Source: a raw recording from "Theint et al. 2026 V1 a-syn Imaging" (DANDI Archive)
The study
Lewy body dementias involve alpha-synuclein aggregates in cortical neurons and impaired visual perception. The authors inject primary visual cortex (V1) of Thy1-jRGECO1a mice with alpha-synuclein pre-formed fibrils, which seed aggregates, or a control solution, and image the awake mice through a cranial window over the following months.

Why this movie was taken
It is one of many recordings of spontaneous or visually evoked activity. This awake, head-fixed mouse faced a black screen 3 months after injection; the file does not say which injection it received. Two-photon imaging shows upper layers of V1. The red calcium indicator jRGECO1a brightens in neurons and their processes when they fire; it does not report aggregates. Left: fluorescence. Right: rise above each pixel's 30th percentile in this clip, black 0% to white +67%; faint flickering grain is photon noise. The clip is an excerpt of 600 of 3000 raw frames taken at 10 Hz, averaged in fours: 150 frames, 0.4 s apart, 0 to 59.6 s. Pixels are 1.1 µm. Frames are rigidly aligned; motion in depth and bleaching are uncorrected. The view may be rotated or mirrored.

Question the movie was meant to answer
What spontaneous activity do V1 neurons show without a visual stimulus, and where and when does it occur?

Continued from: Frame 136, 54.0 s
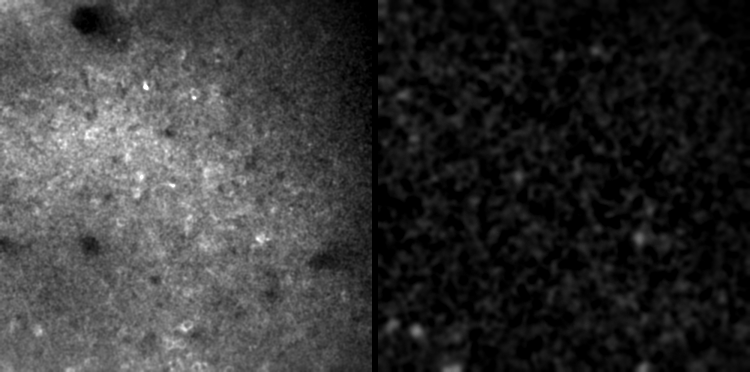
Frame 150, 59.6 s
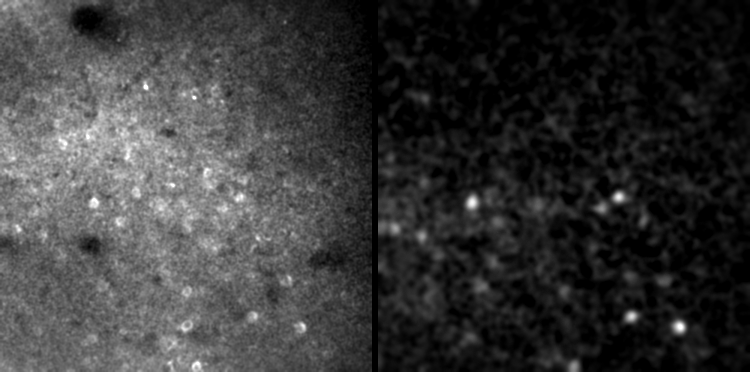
V1 ends the clip as it began, with firing passing among small, changing groups of cells, interrupted by near silence. The weak recovery of 54.0 s lapses, different scattered neurons fire at 55.2 and 55.6 s, and almost every cell is at rest by 56.0 s. At 56.4 s a right-of-centre neuron bursts beside the site that was faint at 54.0 s. At 56.8 s it stays strong as its close neighbour, an upper neuron and a left-side one join over a mild neuropil rise. The left-side cell dips at 57.2 s and is the only clear response at 57.6 s, so cells recruited together again differ in when they fire. Outlines jump at 56.8 s and return by 57.2 s, so a brief depth shift may add to the weaker members of this group.

After another lull, neuropil returns at 59.2 s with the left-edge neuron, faint at 58.8 s, leading; it is already declining by 59.6 s. Two lower-right neurons, one left of centre and one right of centre now lead, over neuropil strongest in the lower left. One of the lower-right pair is the neuron that flared at 2.0 s. Several rings sharpen as the cells brighten, so a depth shift may inflate this final rise.

Over this minute, spontaneous activity is sparse, recurring and distributed, without a consistent spreading direction. It does not reveal which injection the mouse received.

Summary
V1's upper-layer pyramidal neurons fire in short bursts that raise calcium and brighten jRGECO1a, while neuropil glow reflects pooled activity in dendrites and axons. Recurrent, thalamic and arousal-related inputs probably set the background from which a few cells burst. Starting with few cells active at 0.0 s, V1 alternates between near silence (11.6, 13.6, 34.8, 38.8, 52.8 and 56.0 s; deepest at 34.8 s) and episodes lasting roughly 0.4 to 2 s. Neuropil rises broadly by about 9 to 14% at 2.4 to 3.2, 5.6, 8.4, 15.6, 19.6, 26.0 to 26.8, 32.0 and 37.6 s; later rises are smaller. Within them, scattered neurons join and drop out at different times, so leadership changes within a second. Certain neurons return: one dominates at 34.0 s and again at 37.6 s, another fires at 4.4, 10.4 and 31.6 s, and a ring-shaped one at 15.6 to 18.0, 25.6, 45.2, 46.4 and 50.0 s. Some bursts occur almost alone, as at 4.4, 12.4 and 46.8 s. Tissue displacement is clearest at 15.6 to 18.0 s, with smaller shifts near 32.0 and 56.8 s, and may enlarge those changes.

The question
The movie answers this partly. Without a visual stimulus, V1 shows sparse, recurring bursts distributed across the labelled tissue, with changing membership and no consistent spreading direction. The quiet frames at 13.6 and 34.8 s contrast with 8.4, 15.6 and 26.8 s, when scattered somata and neuropil rise together, and with 36.8 and 59.6 s, when different neurons lead. The number of strongly active somata follows neuropil without a lag at this frame rate (r about 0.75). Single-cell bursts at 34.0 and 48.8 s are the most secure, though their peaks exceed the display range. The exact size of field-wide rises is less secure because of depth motion, but bright and dim frames show nearly the same resting structure, and large changes such as 19.6 and 38.8 s come with little change in cell outlines. Spike counts, causes and true synchrony are unresolved at 0.4 s without running or pupil records; in darkness, V1 excitatory neurons respond little to running in other work [PMC5030095]. One minute from one animal with unknown injection says nothing about alpha-synuclein's effect.

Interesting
1. Neuropil and somata usually rise together but can separate: neuropil is raised at 11.2 and 39.2 s with few somatic responses, while single cells fire in quiet tissue at 4.4, 12.4 and 46.8 s. Diffuse input may often stay subthreshold locally. Confidence is moderate that they separate, low on mechanism. Test with volumetric or motion-referenced imaging, pupil and running records, and labelled thalamic axons.

2. Neurons recruited together stop separately (32.0 to 32.4 s; 34.0 to 34.4 s). Steep falls fit the indicator's half-decay of 110 to 180 ms in V1 [PMC6181368], so a signal that persists suggests continued firing. Cell-specific drive or inhibition may limit each burst. Confidence is good that durations differ, especially at 34.4 s where the tissue hardly moves, and low on mechanism. Test with faster imaging plus a calcium-insensitive reference, then manipulate parvalbumin or somatostatin interneurons.

3. One compact upper-left body stays bright throughout without a clear rise. It could be lysosomal indicator, known in these mice [PMC6181368], autofluorescent material or a cell with high resting calcium. Confidence is high for its persistence, low for its identity. Test with spectral imaging, then post hoc LAMP1 and phospho-synuclein staining of the same site.

